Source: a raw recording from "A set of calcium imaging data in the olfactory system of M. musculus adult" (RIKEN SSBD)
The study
The collection holds in vivo two-photon GCaMP recordings from the adult mouse olfactory system (sensory neuron cell bodies, their axon terminals in glomeruli, and mitral/tufted cells). It was made to compare activity during nasal airflow (natural breathing, artificial sniffing or continuous flow) and during odors at several dilutions.

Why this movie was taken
It is one trial of an odor series, methyl benzoate 1:100 (dilution inferred from the file name), in a living tracheotomized mouse with artificial sniffing, one cycle per 0.6 s (inferred). GCaMP3 reports calcium in mitral/tufted cells, probably their dendrites in glomeruli (inferred). Both panels show the same 509 x 509 µm field. Left: fluorescence in gray. Right: dF/F against the mean of 48-53 s; black no change, red to yellow to white increase, blue to cyan decrease. There are 88 frames, 0.429 s apart (3-frame running mean), from 39.9 to 77.3 s of an 81 s recording. Stimulus times are not recorded; onset near 55 s is inferred from signal timing in other trials. Single sniffs are not resolved, flicker may be aliasing, and motion and bleaching are uncorrected. The trial was not chosen for its content and may be uneventful.

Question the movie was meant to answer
Does mitral/tufted cell calcium change around the odor period, and if so where, when and in which direction?

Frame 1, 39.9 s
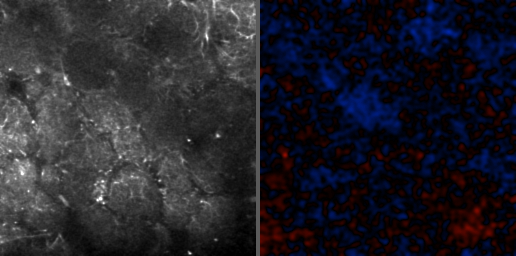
The mitral and tufted cells of this olfactory bulb are in their pre-odor state, showing only weak, patchy calcium differences. The GCaMP3 signal outlines rounded territories of fine, textured neuropil roughly 100 µm across, probably glomeruli filled by these cells' apical dendritic tufts, with brighter strands that look like individual dendrites. From other work, each glomerulus gathers axons of sensory neurons expressing one receptor type; their glutamate excites the tufts, while periglomerular and other interneurons restrain them. An odor can therefore raise calcium in some glomeruli and lower it in others. Airflow alone can also drive sensory neurons, many of which are mechanosensitive, so artificial sniffing probably sustains some background activity here.

The trial asks which glomeruli methyl benzoate excites or suppresses on top of that rhythm. Now, one glomerulus-sized domain in the middle of the field sits about 9% below its 48-53 s reference, a fainter one elsewhere is also low, and a few peripheral patches sit slightly above. Their coherent extent, against fine-grained noise, suggests that tufts within a glomerulus vary together, but a single moment cannot separate ongoing activity from drift, bleaching or movement. Because the reference lies later, "below" means only less calcium than then, not inhibition.

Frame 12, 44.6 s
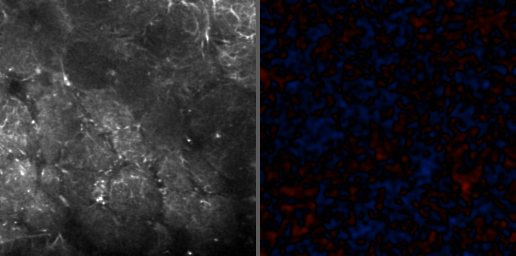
The mitral and tufted cells are still at baseline. Their calcium fluctuates weakly, and no glomerulus holds a lasting change. The central domain that sat below reference was back near it within about a second, when several neighbouring glomerular territories were slightly above. That excess then faded unevenly, lingering longest in a small, bright central glomerulus and its neighbour, and by 44.6 s only faint, scattered differences remain. The central deficit reversed too fast for drift or bleaching, so it was probably ongoing activity.

Ongoing synaptic drive to the tufts probably varies a little from moment to moment, perhaps through airflow-driven sensory input and local inhibition, although aliased sniff responses could look the same. A thin deficit along one bright process, probably a dendrite, lasted for several seconds and could be slight tissue displacement. These fluctuations set the floor: an odor response should be stronger, or stay longer in the same glomeruli.

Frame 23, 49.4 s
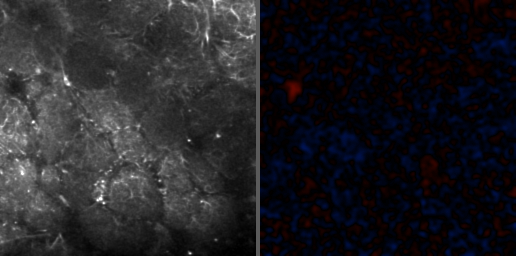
The mitral and tufted cells remain spontaneously active before the inferred odor onset, with weak calcium rises shared by neighbouring glomeruli. By 46.8 s a broad rise spans the central glomeruli. It is strongest in the small bright glomerulus noted earlier and in a larger one beside it, which had been below reference at 45.5 s. Both stay raised at 47.6 s, the excess is weaker and more central at 48.5 s, and it is gone by 49.4 s, when a central territory lies slightly below reference.

Such grouped waxing and waning probably reflects shared airflow-driven input or common local inhibition, although aliased sniffing could produce it too. From 48.9 s a compact patch about 30 µm across brightens on its own near the field's edge, reaching about 9% by 49.4 s. The same patch also flickers alone before the odor in two repeat trials of this series, so it is probably one structure with its own spontaneous activity, such as a small glomerulus or a local tuft, and not a product of movement. We are now inside the reference window, which makes some of the quiet expected.

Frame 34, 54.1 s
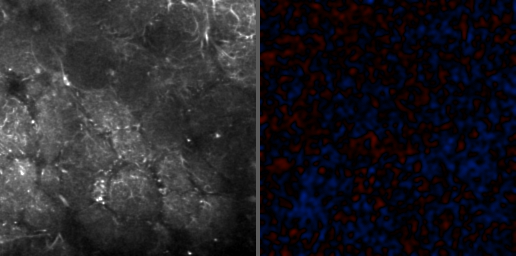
The mitral and tufted cells are still fluctuating around baseline, and no glomerulus yet shows a sustained change that could be assigned to methyl benzoate. The central glomeruli recover to slightly above reference by 50.2 s, part of them dips at 52.4 s, and a neighbouring band is up at 53.2 s. Separately, two distant glomerulus-sized territories rise together at 51.9 s and have largely lost the excess one frame later. One of them is then below reference at 53.2 and 54.1 s.

Because different glomeruli move in different directions, the earlier idea of shared drive needs refining: each probably also follows its own sensory input and local inhibition. However, a drop that abrupt is fast for GCaMP3, so sniff aliasing or slight movement could contribute. The deficit at 54.1 s is too weak and brief to call odor inhibition.

The compact patch persisted weakly to 49.8 s and was gone by 50.2 s, as expected of a brief local calcium transient.

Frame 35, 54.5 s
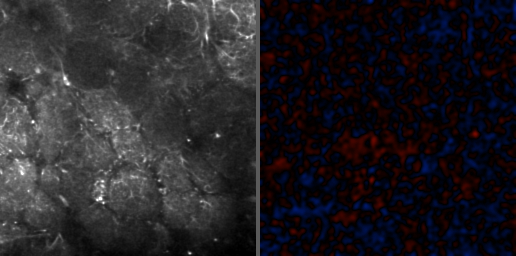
The mitral and tufted cells show a slight calcium rise in the central glomeruli, but it is still no larger than their pre-odor fluctuations. The small bright central glomerulus and its neighbours, faintly above reference at 54.1 s, are a little higher and more continuous at 54.5 s. Meanwhile, the deficits in two outlying territories have mostly broken up, and one now contains patches slightly above reference. This further weakens any reading of those deficits as odor inhibition.

The central rise probably reflects a modest increase in sensory drive or a release from local inhibition. It falls just before the inferred odor onset, but these glomeruli have risen and fallen like this before, so only persistence or growth would point to methyl benzoate.

A pinpoint increase beside a bright punctum in a dim territory could be calcium in a small process, but slight tissue movement would look the same.

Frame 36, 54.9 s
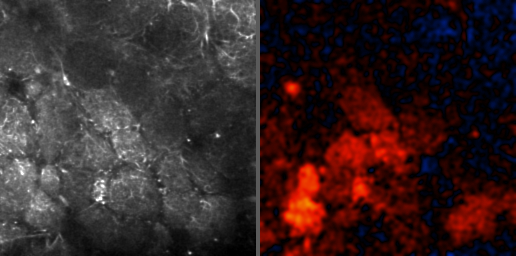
The mitral and tufted cells now respond strongly in selected glomeruli, the first change clearly above their spontaneous fluctuations and probably the start of the methyl benzoate response. Calcium rises most, by about 35-45%, in two adjoining glomeruli that were near or slightly below reference at 54.5 s and in a small territory rich in bright puncta, and their tufts brighten in the raw fluorescence too. The central glomeruli, the territory above them and a distant glomerulus rise less, while the large round glomerulus beside the punctate one gains only about 9%. Two repeat trials of the same odor begin at the same moment, which supports a stimulus-locked onset.

The rises follow glomerular borders, so sensory axons whose receptors bind the odor are probably releasing glutamate onto particular tufts, depolarizing them and opening calcium channels. Graded strength could reflect receptor affinity, local inhibition or different latencies. The compact patch about 30 µm across that flickered near 49 s also rises, so it is a structure with both spontaneous and odor-period activity.

The faint central rise at 54.5 s may have been this onset, since frame averaging blurs its timing. Deficits elsewhere remain too weak to call inhibition.

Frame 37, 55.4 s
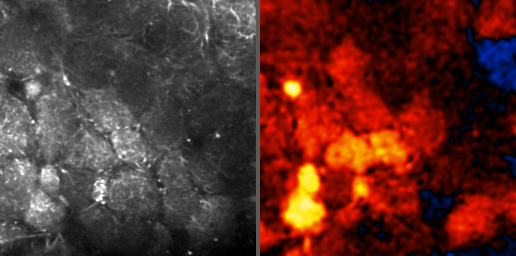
The mitral and tufted cells strengthen their response and recruit more glomeruli, supporting the odor-onset reading. The two leading glomeruli and the isolated spot are now strongest, roughly doubled, and the central pair climbs steeply, while the distant glomerulus gains less. A dim territory and the large textured glomerulus between the spot and the leading pair, both near reference at 54.9 s, now join. Growing sensory input probably summates over successive sniffs and recruits less sensitive or later inputs, although GCaMP3's slow kinetics and frame averaging also stretch the rise. The fainter rise between glomeruli may be out-of-focus dendrites or scattered light.

The isolated spot appears as a bright disc in the raw fluorescence. At about 30 µm it is large for a mitral or tufted soma, so a small glomerulus or the edge of one is more likely.

A dim glomerulus at the field's edge now has a coherent, sharply bordered deficit of about 11%, while its bright, strand-rich neighbour rises by about 20%. Interneurons driven by active glomeruli may be suppressing its ongoing activity, or its own sensory drive may have fallen, but persistence is needed to separate this from earlier brief dips.

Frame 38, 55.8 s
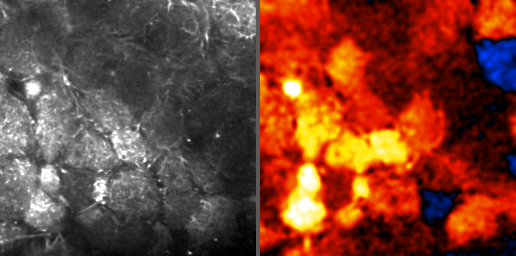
The mitral and tufted cells are now driven in opposite directions: excitation is still spreading while two glomeruli lose calcium. The large textured glomerulus between the isolated spot and the leading pair was about a third above reference at 55.4 s and now, at about 80%, matches the weaker of the central pair. A small glomerulus below the punctate territory climbs from 25% to about 60%. Such late, steep recruitment probably reflects slower or weaker sensory input reaching threshold, or local inhibition giving way. The leading pair and isolated spot are still climbing, so excitation has not peaked.

The deficit in the dim edge glomerulus has deepened, and a patchy dip at 55.4 s now fills a second whole territory with sharp borders, right beside a rising glomerulus. Defocus would hardly split neighbours this way, and both deficits recur in two repeat trials, which strengthens the case for odor-evoked suppression. The movie does not show its cause. Interneurons recruited by active glomeruli are one candidate, but in other work most such calcium decreases came with less glutamate input to the same glomerulus (PMC8059884), so the odor may instead reduce these glomeruli's ongoing sensory drive.

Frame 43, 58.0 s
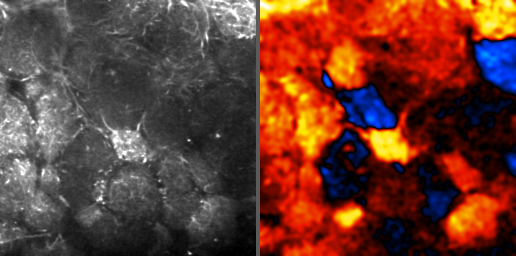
The mitral and tufted cells move from a broad excitatory volley to a sparser pattern, with some glomeruli passing from excitation into suppression. The leading pair and punctate territory stay strong through about 56.2-56.7 s, then lose most of their excess by 58.0 s, while the isolated spot holds until 57.1 s and has lost about half. The territory above the central pair, still raised by about 30% at 55.8 s, crosses below reference by 56.7 s and deepens. The small bright glomerulus's partner collapses from about 75% to patchily below reference by 57.5-58.0 s, and the dim round territory also returns to about reference.

The small bright glomerulus, by contrast, stays high, as do the small one below the punctate territory and the distant glomerulus, while the dim edge glomerulus remains suppressed. This divergence argues against whole-field defocus or simple odor offset. Sensory adaptation could end some responses, but going below reference suggests delayed inhibition from periglomerular or short-axon interneurons, or loss of ongoing sensory drive. Sustained glomeruli probably receive stronger input or escape that inhibition.

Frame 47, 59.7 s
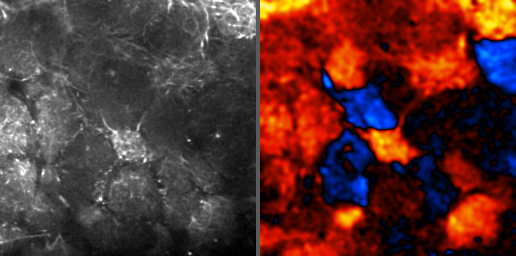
The mitral and tufted cells now relax gradually instead of collapsing, while suppression spreads and deepens. The small bright glomerulus and the small one below the punctate territory fade step by step but stay well raised, and the textured glomeruli beside the suppressed central territories fall further. The distant glomerulus changes little. The bright glomerulus's former partner turns increasingly below reference, in about three quarters of its centre by 59.7 s. The dim neuropil next to it is low as well, and the punctate territory, among the first responders, passes from about reference at 58.0 s to about 20% below. The suppressed territory above them deepens only slightly. GCaMP3 decay alone would not carry calcium below its starting level, so persistent interneuron inhibition, withdrawn sensory drive or after-hyperpolarization following the earlier burst is likelier. A small raised island inside the partner may be a cell or passing dendrite escaping this suppression.

A fibrous territory near the suppressed edge glomerulus climbs slowly as the surrounding neuropil fades, suggesting delayed input or disinhibition, so this is not a uniform decay.

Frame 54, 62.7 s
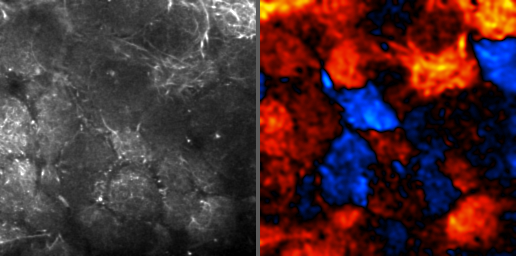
The mitral and tufted cells are losing their excitation at different rates, while suppression persists. The small bright glomerulus declines steadily from about 60% to 14% above reference, and its tufts dim in the raw fluorescence too. The small glomerulus below the punctate territory also weakens, as does the textured glomerulus next to the suppressed territories, whose outer neighbour stays higher. Three seconds is long for GCaMP3 decay alone, so synaptic drive is probably dwindling, through sensory adaptation, clearing odor or continuing inhibition; the odor's end is not recorded.

The fibrous territory instead keeps climbing, to nearly 50%, and now rivals the strongest responders, which supports delayed input or disinhibition. Bright puncta elsewhere keep their place and brightness, so a focus shift is not needed to explain it. The dim edge glomerulus, the former partner of the small bright one and the territory above it stay below reference with sharp borders, so their inhibition, or loss of background drive, outlasts much of the neighbouring excitation. The raised island inside the partner vanished by 60.5 s, so it was probably lingering local activity rather than a process lastingly spared from suppression.

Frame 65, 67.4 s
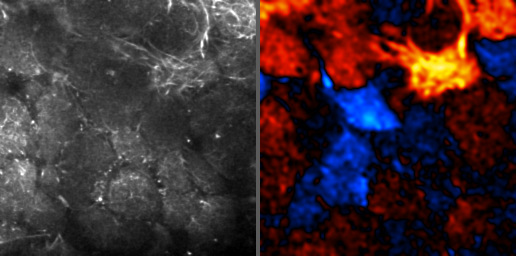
The mitral and tufted cells first hold a slowly fading plateau, then several glomeruli reset almost together. Through 66.6 s the round outlying glomerulus with curved bright dendrites stays moderately raised, by about 25%, and the suppressed edge glomerulus and central territories barely change; the small glomerulus below the punctate territory and the small bright one fade. By 67.4 s the outlying glomerulus has lost most of its excess, its elongated neighbour falls to reference, and the small bright glomerulus slips faintly below it. The edge suppression weakens too.

Excitation and suppression shrinking together would fit the odor drive ending, with interneuron inhibition relaxing as its input stops or ongoing sensory drive returning. The fibrous territory rises in the same step and its strands brighten in the raw fluorescence, probably disinhibition or an off-response. Two repeat trials show this step at the same time and in the same glomeruli, and isolated puncta keep their place and brightness through it. A timed change in the stimulus therefore explains it better than chance tissue movement, though movement locked to the stimulus is not fully excluded. The upper suppressed glomerulus stays low, so its inhibition, or loss of sensory drive, outlasts this step.

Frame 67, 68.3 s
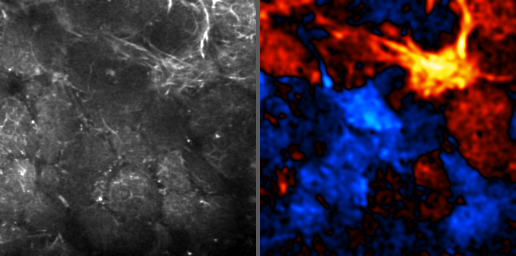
The mitral and tufted cells shift further toward suppression, but glomerulus by glomerulus. Several glomeruli that were excited in the odor period now fall clearly below reference: the round outlying one and the small bright one reach about 20% below, the two that led the response about 18% below, and the tufts of the small bright one dim in the raw fluorescence. A large glomerulus beneath the fibrous territory, barely responsive until now, instead climbs, as does a small one, and the elongated glomerulus between them, excited earlier, becomes a suppressed wedge. The suppressed edge glomerulus reverses to slightly above reference while its strand-rich neighbour loses excitation. The fibrous territory rises further, from about 58% to 78%.

Such inversion looks like an off-response: in other work, mouse mitral and tufted glomeruli active after an odor are largely different from those active during it (PMC13066794). Post-excitatory inhibition, adapted sensory axons and release from interneuron control could all contribute. Two repeat trials invert the same glomeruli at the same time, and opposite changes across sharp borders argue against bleaching. Fine dendrites become more distinct in several glomeruli, and a thin process appears beside the fibrous territory, probably as diffuse tuft signal fades around processes that keep their calcium.

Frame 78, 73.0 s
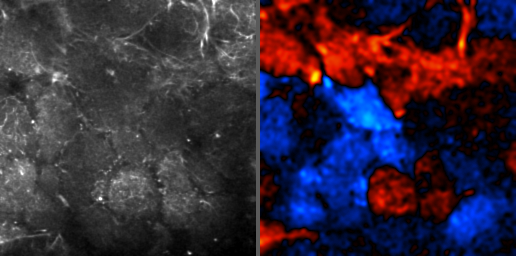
The mitral and tufted cells are letting their late excitations subside while the central suppression persists. The large glomerulus beneath the fibrous territory declines smoothly to about reference by 73.0 s. The small riser near it peaks around 71 s and then fades, and the elongated wedge between them loses some of its deficit, as expected if a transient off-response and its local inhibition relax together. The round glomerulus beside the punctate territory, a weak odor responder, instead rises steadily to about 17% with a sharp outline, perhaps through disinhibition.

The upper suppressed glomerulus does not recover; it deepens slightly to about 32% below reference. The small bright glomerulus bottoms out near 28% below, so it has passed from the longest central excitation into the same suppression. Whole-field fluorescence shows no net loss, so bleaching does not sustain these deficits.

The fibrous territory peaks near 69 s and then falls steadily as its strands dim, while another long process sharpens nearby and a second emerges at the field's edge. A compact bright spot at the tip of the upper suppressed glomerulus climbs from about 30% to 70%. The same sequence unfolds in two repeat trials, which supports slow calcium changes in different dendrites over progressive movement of the tissue.

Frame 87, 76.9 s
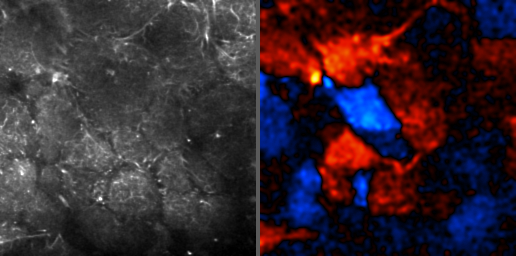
The mitral and tufted cells are regaining calcium in some central glomeruli while the upper suppressed one stays low. The former partner of the small bright glomerulus, suppressed since about 60 s, climbs from below reference at 73.4 s to near it at 74.3 s, then steeply to a sharply bordered excess of 25-30% by 76.0-76.9 s. Its tufts brighten in the raw fluorescence too. The small bright glomerulus itself recovers only partly, from about 26% to 8% below, and the dim round territory across from it rises slowly. Returning spontaneous input or rebound from suppression could do this, at staggered times because each glomerulus has its own circuit.

The fibrous territory fades to about reference, one long process disappears while another lengthens, and a thin strand emerges between glomeruli. The partner's recovery begins within about a second of the same time in two repeat trials, puncta keep their place, and the fine texture of most territories is again close to its pre-odor pattern. These observations favour calcium returning to particular tufts and dendrites over slow axial shift. The recovery is therefore probably a delayed consequence of the stimulus, although no odor-free trial is available to show what the airflow protocol alone would do.

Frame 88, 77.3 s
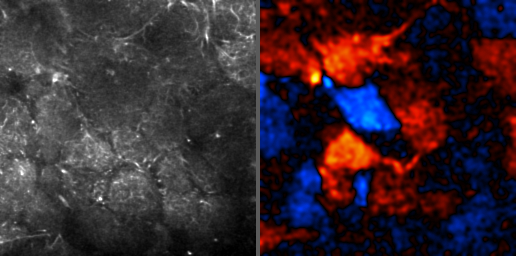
The mitral and tufted cells keep regaining calcium, still one glomerulus at a time. The small bright glomerulus's former partner gains further, from about 31% to 45% in this one step, well beyond its pre-odor fluctuations of 1-3%, and the small bright one returns almost to reference. The upper suppressed territory remains clearly low, about 30% down, with a sharp line where the two meet. Bleaching, or one shift affecting both equally, would hardly separate adjoining territories this way, so they probably differ in sensory input or local inhibition, with the lower one released first. A territory at the field's edge also rises slightly.

The V-shaped strand between glomeruli persists. It appears in the same place and at the same late time in two repeat trials, so it is probably a dendrite filling with calcium. The movie thus ends without a full return to baseline, about ten seconds after the abrupt step that probably marked the odor's end. Whether the upper deficit is lasting inhibition or lost sensory drive stays open.

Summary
In the olfactory bulb, sensory axons carrying one receptor type converge on each glomerulus and excite the tufts of mitral and tufted cells, while local interneurons restrain them. Until 54.5 s, these cells' calcium fluctuated by only a few percent, sometimes together in neighbouring glomeruli. At 54.9 s two adjoining glomeruli and a punctate territory rose strongly, and others joined by 55.8 s. A dim edge glomerulus and a second small territory fell without first rising. The territory above the small bright central glomerulus rose by about 30%, then fell below reference by 56.7 s.

By 58.0 s excitation was sparser; the bright glomerulus's partner had collapsed from about 75% to patchily below reference, and the punctate territory soon followed. Excitation faded unevenly until about 67 s. Then, within about a second, many excited glomeruli dropped below reference, the edge glomerulus reversed to above it, and the fibrous territory rose to a peak near 69 s. From 74 s the partner recovered and overshot to about 45% by 77.3 s. The upper suppressed glomerulus never recovered.

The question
Yes, calcium changes around the odor period, in both directions and within glomerular borders. Excitation begins at 54.9 s and suppression at 55.4-56.7 s; both far exceed earlier fluctuations and appear in raw fluorescence too. Two repeat trials show the same glomeruli changing at nearly the same times, including the step at 67.4-68.3 s and the late recovery, whereas pre-odor fluctuations hardly repeat. The later changes therefore probably belong to the stimulus, with odor ending near 67 s. Puncta stay in place and the field does not dim, so drift and bleaching are poor explanations. No stimulus record or odor-free trial is available, so methyl benzoate remains the probable cause. Movement locked to the stimulus is not strictly excluded, and the movie cannot separate interneuron inhibition from reduced sensory drive.

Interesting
1. Glomeruli invert after the probable odor offset: those excited during it fall 15-25% below reference, and a few quiet or suppressed ones rise. This resembles the inverted off-responses reported in mouse mitral and tufted glomeruli (PMC13066794). The sequence is well supported, the cause is not. Varying odor duration should move the step; imaging sensory terminals would show whether inversion begins in the axons.

2. Suppressed glomeruli darken well below their pre-odor level, up to about a third, suggesting that ongoing activity, perhaps airflow-driven, keeps resting calcium high. In other work such decreases usually came with less glutamate input (PMC8059884), which makes lost sensory drive as plausible as lateral inhibition. Stopping the artificial airflow, or blocking glutamate receptors, should produce the same darkening.

3. Strands appear with particular active glomeruli: beside the small bright one at 58.0 s, across the fibrous one at 67.4 s, and by raised territories at 77.3 s. They recur in the repeat trials at matching times while puncta stay sharp, so they are probably dendrites of cells serving those glomeruli, visible when calcium rises. Fast volumetric imaging with a calcium-insensitive red label would confirm it.

